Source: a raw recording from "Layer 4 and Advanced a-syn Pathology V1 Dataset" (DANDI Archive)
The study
Alpha-synuclein preformed fibrils, which seed Lewy-like aggregates, were injected into mouse primary visual cortex (V1), and neuronal calcium was imaged there in vivo: layer 4 at 3-6 months after injection, and other mice at about 11-13 months.

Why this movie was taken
It is one of many runs collected to follow V1 activity after injection. This is a spontaneous run (spont02) in live Scnn1a-Cre:GCaMP8s mouse 1095, 6 months after injection; whether it received fibrils or was a control is not stated. Two-photon imaging of GCaMP8s, mainly in layer 4 excitatory neurons; it brightens when they fire and does not label aggregates. Left: fluorescence, fixed contrast. Right: same field, rise above each pixel's 30th percentile in this clip (dF/F, black 0% to white +97%), so steady brightness is removed; fine speckle is noise and embossed edges are motion. The 59.6 s excerpt comes from the middle of a 3000-frame run (10 Hz); four raw frames are averaged per frame (0.4 s), so faster events blur. Frames were rigidly aligned (largest shift 2 px) and smoothed; bleaching is uncorrected. No spatial scale; orientation may be rotated or mirrored. No stimulus is listed.

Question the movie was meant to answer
Which cells, if any, change in calcium signal during spontaneous activity, when, and are changes isolated or shared across the field?

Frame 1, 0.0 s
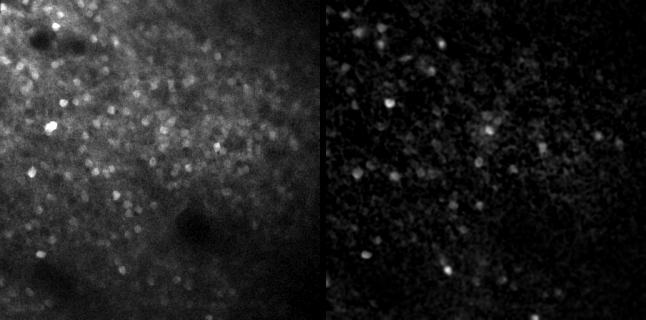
These are mainly excitatory layer 4 neurons of mouse V1, the main cortical recipients of visual thalamic input, which they pass on to one another and to the upper layers. When such a neuron fires, voltage-gated channels admit calcium, which GCaMP8s binds and reports as brightening; pumps and buffers then clear it, so brief bursts appear as transients lasting a fraction of a second to seconds. With no stimulus listed, activity here should reflect ongoing thalamic and recurrent cortical drive, shaped by inhibition and arousal. Fibril-seeded alpha-synuclein could disturb that balance, but this mouse's treatment is unknown and aggregates are unlabelled.

The network is sparsely active as the clip opens. Perhaps two dozen of the many visible somata stand above their own baseline, only a few strongly, and they are scattered among quiet neighbours rather than forming one active patch. One small central group has several raised cells in a faint halo, perhaps active neuropil or out-of-focus cells. The brightest soma in the fluorescence view hardly registers in dF/F, so its calcium or indicator level is steadily high rather than newly raised. Dark cell-free gaps are probably blood vessels. One frame cannot tell whether the active cells began firing together.

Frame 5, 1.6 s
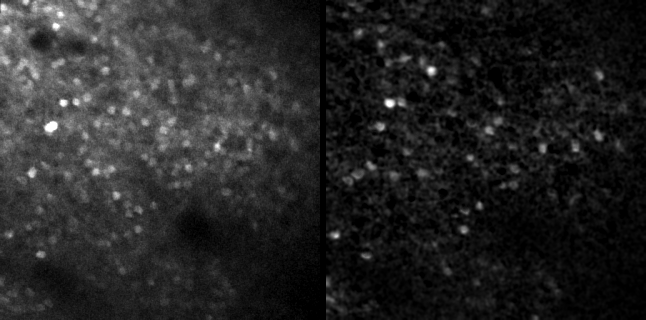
The active set of layer 4 neurons is turning over cell by cell, with no sign of one network-wide burst. One soma in the upper part of the populated area, weakly raised at first, climbs steeply by 0.8 s and stays high. The brightest soma, flat at 0.0 s, gains a modest rise along one side by 0.4 s and holds it, so it is active as well as bright. The immediate neighbour of the strongest cell joins only gradually, from about 0.8 s, and a low soma at the field edge climbs steadily throughout, probably as its firing builds. Meanwhile two neurons far apart, one near the upper vessels and one low in the field, fade over about a second, as expected when firing stops and calcium is cleared.

The strongest cell stays high throughout, so it is probably firing repeatedly, since GCaMP8s would otherwise decay. The central soma weakens only at the end, though its halo was mostly gone by 0.4 s. These staggered onsets suggest differing inputs rather than a common drive. By 1.6 s the background between somata is about 6% brighter in every quarter of the field, with no unusual sideways shift. Shared synaptic input or a small depth change could do this, so small final rises elsewhere remain uncertain.

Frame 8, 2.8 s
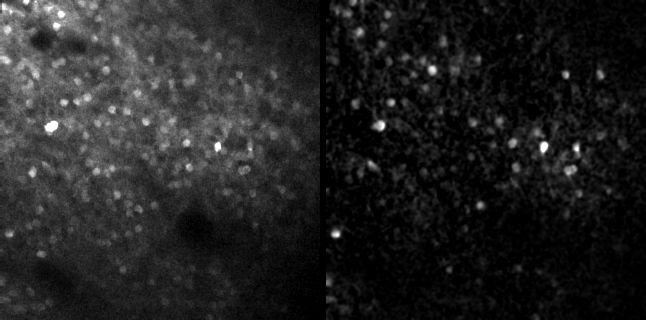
Activity has shifted from one set of layer 4 neurons to another, and this time several cells join almost together. On the side away from the upper vessels, one weakly raised soma jumps to the strongest signal by 2.4 s and holds it, clearly brightening in raw fluorescence too. A neighbour toward the centre and a more distant cell above rise from 2.0 s; two adjoining somata below begin then and strengthen by 2.8 s, as does another beside them. The background between somata brightens across the whole field, by about 9% at 2.0 s, then falls to about 3% by 2.8 s while the new cells keep climbing, so their rises are not simply that haze. Diffuse synaptic input or neuropil activity could cause it, though a small depth change could too. Shared thalamic or recurrent drive to this loose group is plausible, but many intervening cells stay quiet.

Meanwhile, the earlier strongest cell and its neighbour decay, as do the lower soma of the central pair and several low-lying cells, so their firing has probably slowed or stopped. The brightest soma strengthens further, and the low soma at the field edge is now among the strongest.

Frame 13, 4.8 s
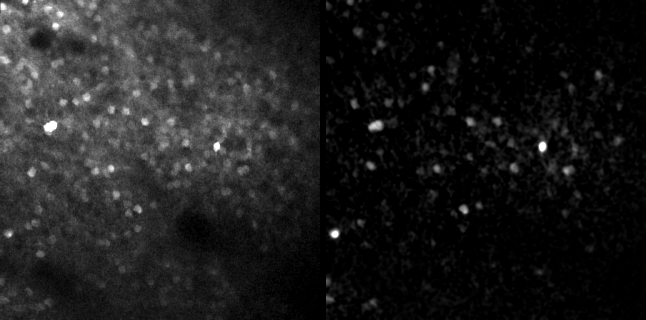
The loosely shared event has broken up into individual time courses. The strongest neuron stays at the top of the dF/F display for the full two seconds, so it is probably still firing repeatedly, though clipping would hide changes in rate. A thin tail below it at 3.2-3.6 s may be a calcium-filled dendrite. The cell beside it holds until 3.6 s and is almost gone by 4.4 s, the neighbour toward the centre weakens, and the adjoining pair dips and partly recovers. If these cells did share an input at onset, it did not sustain them equally; recurrent excitation, inhibition or intrinsic excitability could explain the difference.

Elsewhere, the strong upper soma decays over about 1.5 s. New cells join singly: above the lower vessel gap, one soma climbs from 3.2 s to a peak near 4.4 s as its already active neighbour weakens, and another toward the centre rises by 4.0 s. The brightest soma and one at the low edge remain raised. Activity is still sparse and mostly asynchronous.

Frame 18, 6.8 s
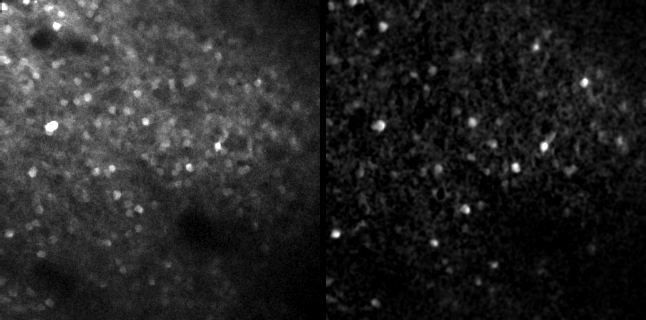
The layer 4 population stays sparse but keeps turning over: as the earlier loose group breaks apart, neurons in other places become active. The strongest neuron's neighbour toward the centre fades to background by 6.4 s, while a different soma, between the strongest neuron and the lower vessel gap, climbs from 5.2 s and is strong by 6.4 s. The adjoining pair brightens together at 5.2 s and then decays. This divergence fits cells that share some input but are driven or inhibited differently.

The strongest neuron stays near the top of the display throughout. A short process beside it at 6.8 s may be a calcium-filled dendrite, although focus or motion could also have exposed it.

One soma beside the upper vessels rises by 6.4 s. Three neurons far apart start in that same frame and peak or nearly so at 6.8 s: one on the far upper side, which jumps sharply, another above it, and a low one. Shared input could explain the timing. The field shifts slightly sideways only at 6.8 s, so motion may exaggerate the peaks but does not account for the onsets. Most cells between them stay quiet.

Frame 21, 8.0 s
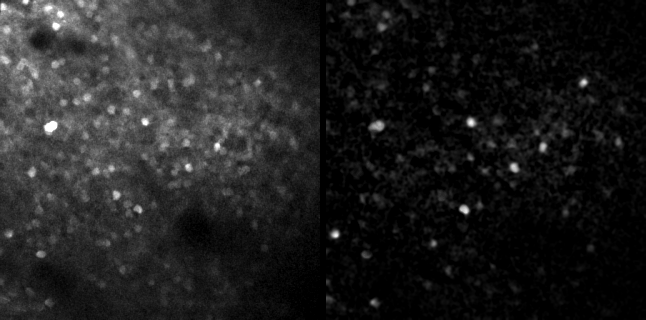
The three distant neurons that rose nearly together now follow separate time courses, with more layer 4 neurons winding down than starting up. The far upper neuron stays strong until 7.6 s, then dims. The cell above it loses almost half its signal by 7.2 s and most of it by 8.0 s, while the low one declines more slowly and keeps about half at 8.0 s. All three outlast the sideways shift, which has reversed by 7.2 s, so the rises were real; their unequal decays fit firing that stopped at different times. A common trigger remains possible but did not sustain them equally.

The formerly strongest neuron declines steadily to a moderate level, probably as its firing slows and calcium is cleared. Its process fades by 7.6 s, which fits a dendrite emptying of calcium or leaving focus. The soma between it and the lower vessel gap stays raised. The brightest soma and the one beside the upper vessels also fall.

The central soma strengthens by 7.2 s and holds, as does one nearer the lower vessel gap, suggesting continued firing. The adjoining pair recovers briefly at 7.6 s amid faint haze, then fades. Activity remains sparse and cell-specific.

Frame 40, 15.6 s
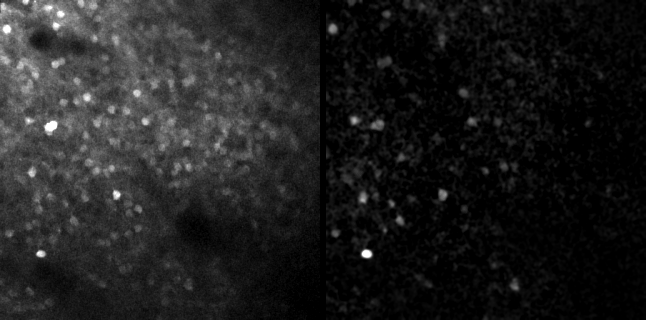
Activity in the layer 4 population has moved away from the cells that led at 8.0 s. The far upper neuron dims by 9.6 s, recovers partly near 11 s and is gone by about 13 s; the one nearer the lower vessel gap is weak by 10.4 s, and the formerly strongest cell fades too, probably as firing slows and calcium is cleared. By 15.6 s that side of the field is nearly quiet.

A small soma between the centre and the low-lying cells takes over first. It jumps at 10.0 s, is strongest at 11.2 s and eases after 12.4 s, while a larger neighbour rises later, from about 11 s, and stays moderately raised. The next leader is a low-lying soma, moderately raised from about 8.4 s. It climbs unevenly, fastest from 13.2 s, and holds the top signal at 14.4 to 15.6 s, also brightening in raw fluorescence. So slow a climb suggests repeated firing with accumulating calcium rather than one burst. A soma beyond the upper vessels and one beside the brightest soma rise late, separately.

At 12.8-13.2 s the brightest soma and several scattered cells strengthen together, then mostly weaken. The accompanying haze is confined to the upper half of the field, which favours patchy neuropil activity or tilt over a uniform brightness change; shared input or arousal is possible.

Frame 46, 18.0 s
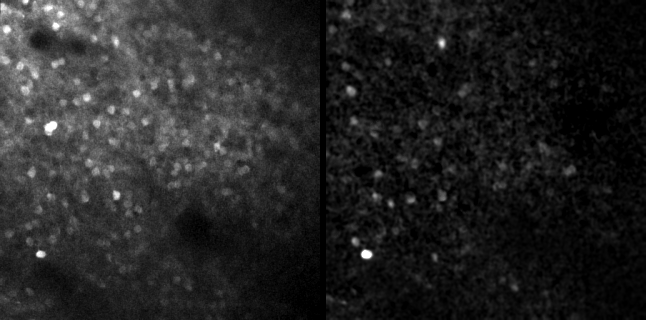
The layer 4 population keeps replacing its active members one by one, while the low-lying leader stays at the top of the dF/F display for the whole 2.4 s. With GCaMP8s kinetics, that plateau points to continued firing rather than a slow tail from one burst, although clipping hides any rate changes.

Two other neurons start up on different schedules. A soma near the field edge, between the upper vessels and the brightest soma, rises by 16.8 s and holds. One beside the upper vessels builds from a faint smear to a strong compact signal at 18.0 s, brightening in raw fluorescence too, probably as firing accelerates. Meanwhile, the brightest soma returns near baseline by 17.6 s and its neighbour weakens more slowly, so they do not share one time course.

At 18.0 s the background between somata brightens by about 5% across the whole field, just as a small soma beside the leader and others along the field edge begin to rise. The field does not move sideways, so shared synaptic input or neuropil activity is plausible, with quiet cells left dark against it; a small depth change could also contribute.

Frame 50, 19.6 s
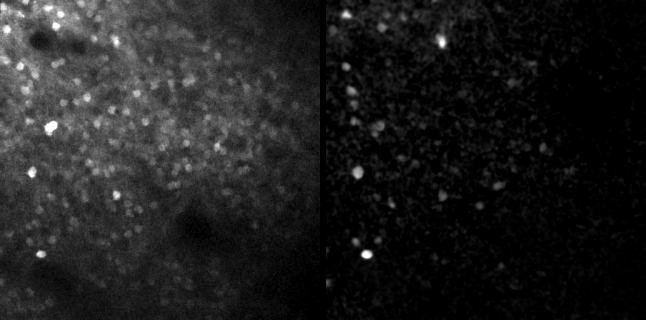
Several layer 4 neurons peak together, then one more is recruited abruptly on its own. At 18.4-18.8 s a small soma beside the leader, a cell toward the lower vessel gap and two near the field edge by the upper vessels all reach or approach their peaks, while the background across the field is about 6% above its usual level. Shared drive is plausible, because these cells rise far more than the background. They then part: the cell toward the lower vessel gap fades fastest, as expected after brief firing, while the others decline more slowly.

A soma between the brightest soma and the low-lying leader is only faintly raised at 18.4 s, jumps by 18.8 s and holds through 19.6 s, brightening in raw fluorescence too. That onset suggests a burst, and the hold probably reflects continued firing, unlike the leader's climb over seconds. The background has fallen to about 2% by then, so this response does not depend on it.

The cell beside the upper vessels and the leader stay strong. A diffuse patch next to that upper cell, brief at 18.4-18.8 s, may be neuropil or an out-of-focus cell. The brightest soma's faint return at 19.6 s could be motion.

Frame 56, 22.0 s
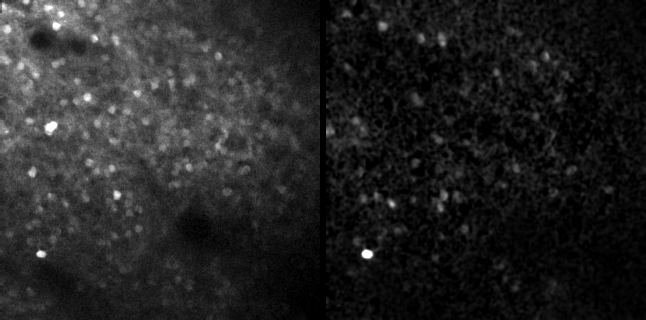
The layer 4 population is mostly winding down, with several neurons losing signal together but gradually. The soma that jumped at 18.8 s dims step by step from 20.0 s and is nearly gone by 22.0 s. The cell beside the upper vessels weakens too and now looks like two adjoining active bodies, so its earlier signal may have mixed two neurons. A string of weaker cells near the field edge also fades. These declines last longer than GCaMP8s clearance after one burst should, so firing is probably tapering off rather than stopping at once. The low-lying leader alone stays at the top of the display, so this is not a field-wide silencing.

Recruitment is modest: a soma toward the lower vessel gap strengthens by 20.0 s and holds until 21.6 s, and a central one appears at 21.2 s, then weakens. By 22.0 s a field-wide mesh suggests motion or defocus, so the final drops and faint new signals, including one beside the upper pair, remain uncertain.

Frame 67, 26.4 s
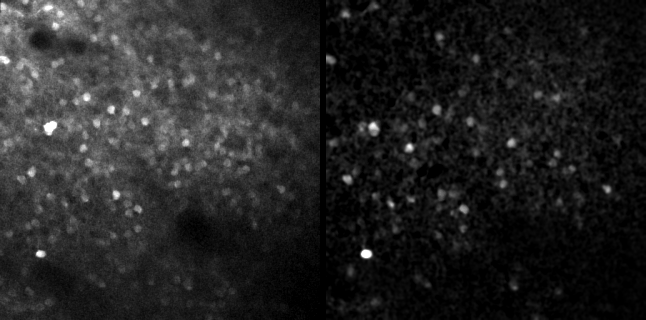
Layer 4 recruits a new, widely scattered set of neurons, and this time several switch on close together. Between 22.8 and 23.6 s the brightest soma, two neurons in the upper-central field, a central soma and one near the lower vessel gap all rise. Shared thalamic or recurrent drive is plausible. Refocusing as the field-wide mesh clears could sharpen the apparent synchrony, but the signals outlast it and the central soma also brightens in raw fluorescence.

Their later courses diverge: the central soma peaks at 24.0 s and stays raised, the one near the gap peaks at 24.8 s, and a far neuron already raised at 22.8 s fades by 24.8 s. A soma between the brightest one and the centre joins only at 25.6 s and strengthens, so recruitment continues singly.

The upper pair fades, while the low-lying leader has stayed at the display's top since about 14.4 s. That suggests prolonged firing or impaired calcium clearance; neither can be tied to pathology here.

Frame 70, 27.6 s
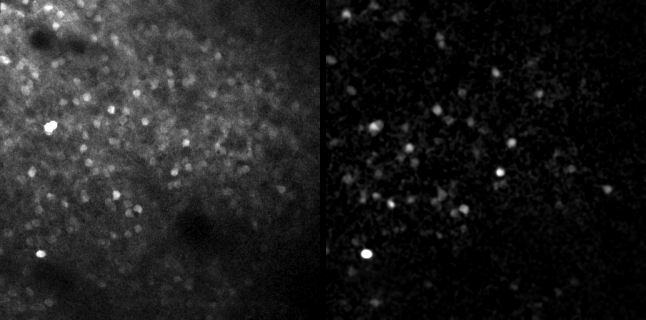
One layer 4 neuron fires up sharply while its surroundings quieten, so recruitment is again cell-specific. The soma between the central cell and the lower vessel gap is weakly raised through 26.8 s, climbs at 27.2 s and is among the strongest by 27.6 s, brightening in raw fluorescence too. This two-step rise suggests a burst with continued spiking. Its immediate neighbour toward the gap fades over the same period, so closeness alone does not give the two cells a shared response. A second soma, far above the central cell, appears at 27.2 s and strengthens, perhaps through shared input, though cells between them do not follow.

The late joiner between the brightest soma and the centre stays strong until 27.2 s, then eases. The brightest soma weakens too, while the central cell and low-lying leader persist. The diffuse background drops at 27.6 s, from reduced neuropil activity or a focus change, but the new responses strengthen despite it.

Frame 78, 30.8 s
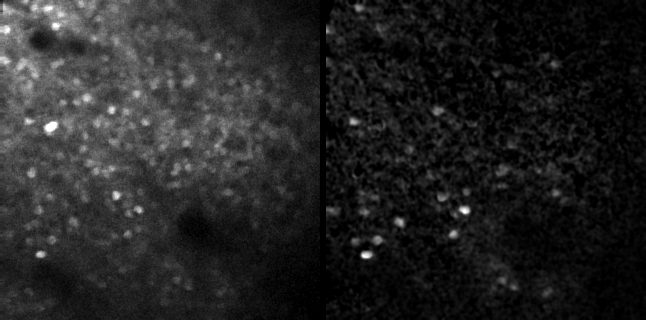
Activity in layer 4 moves from the neuron that had just fired up to cells lying between the lower vessel gap and the low-lying leader. The recently recruited soma loses signal over about 2 s from 28.0 s. This is slower than GCaMP8s clearance after one burst should be, so its firing probably tapers off. On the near side of the vessel gap, a moderately raised neuron climbs from 28.8 s and is among the strongest by 30.4 s. A soma between it and the leader rises separately at 29.6-30.4 s. Its faint tail at 29.6 s could be a dendrite.

The leader finally dims from 29.6 s, before the late motion. Its calcium can therefore fall, which argues against a complete failure of clearance and favours prolonged firing.

At 30.8 s a strong field-wide mesh and the brightest soma's changed outline suggest a focus shift. The sudden spots beside that soma and near the leader are therefore not secure recruitments.

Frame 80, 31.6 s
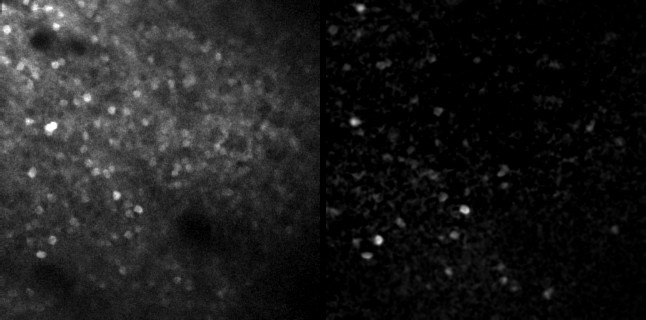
The long-active low-lying leader winds down while its immediate neighbour strengthens, so two adjacent layer 4 neurons change in opposite directions. The leader drops clearly by 31.2 s and is moderate to weak by 31.6 s, dimmer in raw fluorescence too, as expected if its firing slows and calcium is cleared. The neighbour, which appeared during the focus shift at 30.8 s, keeps rising and by 31.6 s rivals the strongest cell in the field, so it is probably firing. Because its onset fell on that shift, a change of depth may have sharpened the exchange, although the leader had already begun to fall. Differing inputs or local inhibition could explain it; one pairing cannot show that either cell caused it.

The strong neuron by the lower vessel gap is still prominent but weakening by 31.6 s. Two somata between it and the leader fade, as does the upper-central one. The field-wide mesh eases over the same 0.8 s, so some of these losses may be refocusing. The signal beside the brightest soma also outlasts the mesh, so that doubtful recruitment now looks genuine. Activity remains sparse and cell-specific.

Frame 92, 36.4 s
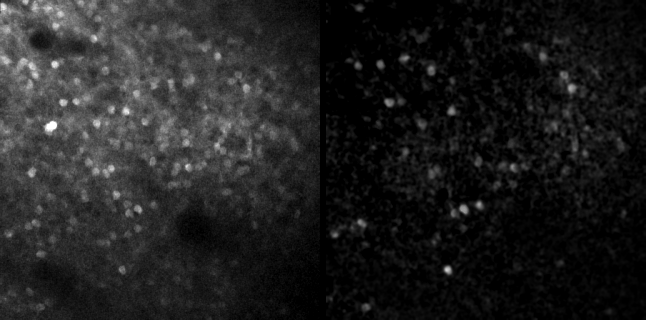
Layer 4 activity passes through brief single-cell responses and then a small group of neighbours, while the whole field darkens and recovers around them. Beside the old leader, the newly active neighbour fades from 33.2 s. The soma on its central side, already active near 30.4 s, climbs again to the top signal at 33.2 s, drops by about two-thirds by 34.4 s and is nearly gone by 36.0 s. That fits a short burst followed by calcium clearance, unlike the leader's prolonged firing. An adjoining pair nearer the field edge does much the same from 34.0 s, and a central soma peaks at 34.8 s.

At 34.4 s fluorescence falls by about 9% almost everywhere within one 0.4 s frame, in dim and bright tissue alike; it stays low until 36.0 s and mostly returns at 36.4 s. So even a loss suggests brain displacement or reduced light more than neurons falling silent together.

The neuron by the lower vessel gap weakens to about a third by 32.4 s, stays low, then recovers by 35.2 s with one flanking soma and, more weakly, the other. Their rise occurs while the field is dark, so it is genuine; shared local or thalamic input is plausible. A low soma begins at 36.0 s and strengthens at 36.4 s, but several distant upper neurons rise mainly as field brightness returns, so their coordination is unproven.

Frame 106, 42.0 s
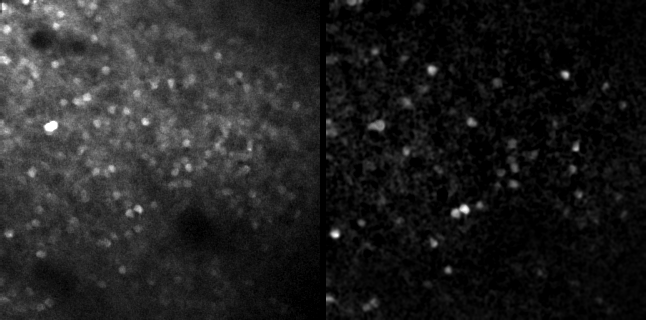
The 36.4 s group separates into individual time courses while layer 4 recruits other neurons. Several cells near the upper vessels fade over the next few seconds. The low soma stays raised until 41.2 s before easing, so its rise was real activity rather than defocus. In a distant upper pair, one neuron fades by 37.2 s as the other strengthens by 38.4 s and persists, again suggesting different drive to neighbours.

Three more neurons become strong by 39.2 s, but on staggered schedules. A low neuron at the field edge is clearly raised by 37.6 s, one toward the centre from the upper vessels builds over about two seconds, and a central soma starts only at 38.8 s. All three stay raised afterwards, probably through continued firing. Shared input may contribute, yet the spread of onsets argues against one common trigger.

Beside the lower vessel gap, the trio dims at 40.0 s. By 42.0 s the middle neuron and one flanking soma are strong again while the other flank weakens slightly, so their apparent coupling is only partial.

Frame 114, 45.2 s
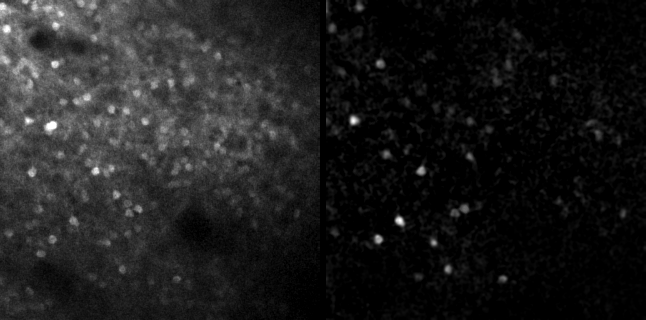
Layer 4 activity passes from one small set of neurons to another, through both gradual and abrupt recruitment. A low soma between the field-edge cell and the trio by the lower vessel gap, the same neuron that burst at 33.2 s, builds from about 43 s and then jumps to the strongest signal at 44.4 s, probably through accelerating firing. One neuron beside the brightest soma jumps in that same frame and is strong by 45.2 s, while a central-low cell and the old leader's neighbour start at 44.4-44.8 s and strengthen together, all brightening in raw fluorescence. This near-common timing, with little haze, makes shared drive plausible, though many cells between them stay quiet.

Meanwhile the low edge cell fades from 43.6 s and is nearly gone by 45.2 s. The trio's two stronger members trade prominence at 43.2 s and then part: one declines from 43.6 s, while the middle neuron stays strong until 44.4 s and halves in the next frame, consistent with only partly shared input. The brightest soma also returns toward baseline while its new neighbour rises, so closeness again fails to predict a joint response.

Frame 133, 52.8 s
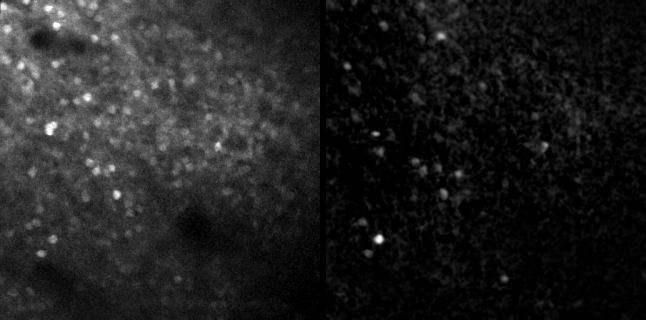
Layer 4 activity moves to new neurons in two steps after a field-wide disturbance. A lone soma below the lower vessel gap is strong from 46 s to about 48 s, and the low soma that led at 44.4 s fades and is quiet by 49.6 s. At 47.2 s fluorescence falls by about 10% almost everywhere within one frame and recovers by 48.0 s. The brightest soma changes outline at the same time, so the tissue has probably shifted in depth; the sharp sliver beside it from 47.6 s is displacement rather than firing.

Between 48.0 and 48.8 s one neuron at the field edge below the upper vessels, another on their central side and three weaker ones around the same vessels switch on. The two strongest stay at or near the top through 50.4 s, well after the field has settled, and the edge cell clearly brightens in raw fluorescence. Shared thalamic or recurrent drive is plausible, but the edge cell then falls to about a third by 52.8 s while the other keeps over half its signal.

Activity also builds between the centre and the lower vessel gap from 50.4 to 51.6 s, perhaps through common local input. The long-active leader of earlier returns weakly at 50.4 s, and as it fades its neighbour rises to the top by 51.6 s. At 52.4-52.8 s the neuron that was strongest between 2.4 and 6.8 s reappears weakly amid mesh, so its recruitment is provisional.

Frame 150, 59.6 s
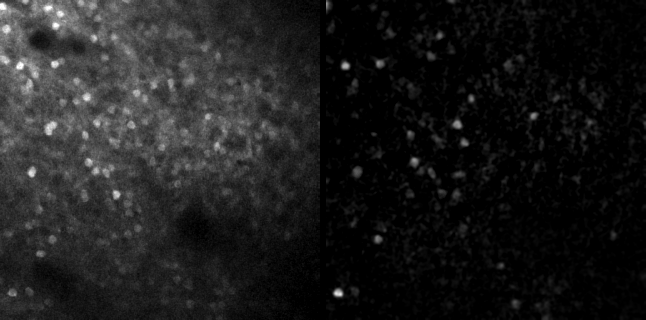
Layer 4 activity changes hands again, ending with several neurons newly raised across the field. The field-edge soma below the upper vessels that led at 48.4-50.8 s is re-engaged, building from 55.2 s and jumping to a peak at 57.2-57.6 s before easing. A low-lying neuron below the brightest soma, last strong near 19 s, switches on at 57.2 s, builds to a peak at 58.4-58.8 s and has lost about half by 59.6 s, probably after more than a second of firing; thin extensions at 58.4 s may be calcium-filled dendrites. Meanwhile, the low soma at the top of the display weakens after 57.2 s, as does the neuron on the central side of the upper vessels, probably as firing slows.

At 59.6 s a low corner neuron, weakly raised since 54.0 s, becomes strongest, while two central somata raised since 58.8 s persist and one beside the upper vessels strengthens slightly. Shared drive is possible, though the clip ends before these rises can be followed. The provisional far central recruitment had already faded by 53.2 s and remains unproven. The sliver vanishes by 58.4 s as the brightest soma dims; with its outline still changing, a depth shift explains this at least as well as falling calcium. The clip ends with sparse, mainly cell-specific activity and no sustained field-wide event.

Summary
Excitatory layer 4 neurons receive thalamic input and excite one another. Spiking admits calcium that GCaMP8s reports as brightening, and clearance returns the signal toward baseline. With no stimulus listed, this network stayed sparsely active for 59.6 s, with scattered neurons taking turns while most cells stayed quiet. Of 152 somata that responded at some point, about a dozen were clearly raised at a time, and 26 at the busiest moment (2.8 s).

Some responses were brief: one soma peaked at 33.2 s and was nearly gone by 36.0 s, then became active again at 44.4 s. One lasted far longer. A low-lying leader climbed from about 8.4 s, held the top of the display from about 14.4 s to 29.2 s, then wound down as its neighbour rose from 30.8 s. It probably fired repeatedly, although clipping hides its rate.

Loosely shared rises appeared at 2.0-2.8, 12.8-13.2, 18.0-18.8, 22.8-23.6, 44.4-45.2 and 48.0-48.8 s, but most split into separate time courses. Common thalamic or recurrent drive is plausible. Fluorescence also fell by about 10% across the whole field at 34.4 and 47.2 s; with changed image structure, tissue displacement explains these drops better than shared silence. The last frame shows several raised cells whose persistence is unknown.

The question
The movie answers this mostly. Many neurons clearly change, mainly as isolated cells or small sets. The strongest evidence is the leader's plateau (14.4-29.2 s) and its exchange with a neighbour (30.8-31.6 s), with raw-fluorescence support, though the neighbour's onset coincided with a focus shift. Quiet cells lie between many members of the small shared rises, and no sustained field-wide event appears.

The timing of onsets gives no clear sign of a common trigger. The most that fell within 1.2 s was 10, near 2.8 s, and randomly shifting each cell's activity in time often produced as many. That test reliably found added events of 12 cells but missed most groups of 8 or fewer, so small ensembles cannot be excluded. The number of cells active together at 2.8 s was above chance, and the average pairwise correlation was slightly positive (0.011); drift in focus could contribute to both. Frames average 0.4 s, and motion or brightness shifts make weak changes near 22.0, 30.8, 34.4-36.4 and 47.2 s uncertain. Treatment is unstated, so no effect of alpha-synuclein can be inferred.

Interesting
1. Individual neurons were often re-engaged: the soma that burst at 33.2 s returned at 44.4 s, and the field-edge cell of 18.4 s returned at 48.4 and 57.2 s. A recurring ensemble is less certain. Six cells raised at 0.0 s were raised again at 36.4 s, where about two are expected, but choosing the best match among all later frames makes this unremarkable. Confidence is high for single-cell recurrence and low for an ensemble. Test it with pairwise correlations across all 3000 frames against time-shifted surrogates, with motion and neuropil removed.

2. The leader stayed above about 76% dF/F for 17 s. The next longest such response in this clip lasted about 5 s, and in another run of this mouse at the same age about 6 s. Prolonged firing, unusual excitability or slowed calcium clearance could explain it; its later return to baseline argues against complete clearance failure. Confidence is high for the plateau and low for its cause. Unclipped traces, targeted electrophysiology, and comparison with known controls and post hoc phosphorylated alpha-synuclein staining would help.

3. Adjacent neurons repeatedly diverged. The leader and its neighbour did so at 30.8-31.6 s and again, more weakly, at 50.4-51.6 s, when the neighbour rose as the leader faded. This may reflect different inputs or local inhibition. I am fairly sure of the divergence but not of any causal link. Test it with lagged correlations over the full run, then single-cell optogenetic stimulation while imaging neighbours and inhibitory cells.

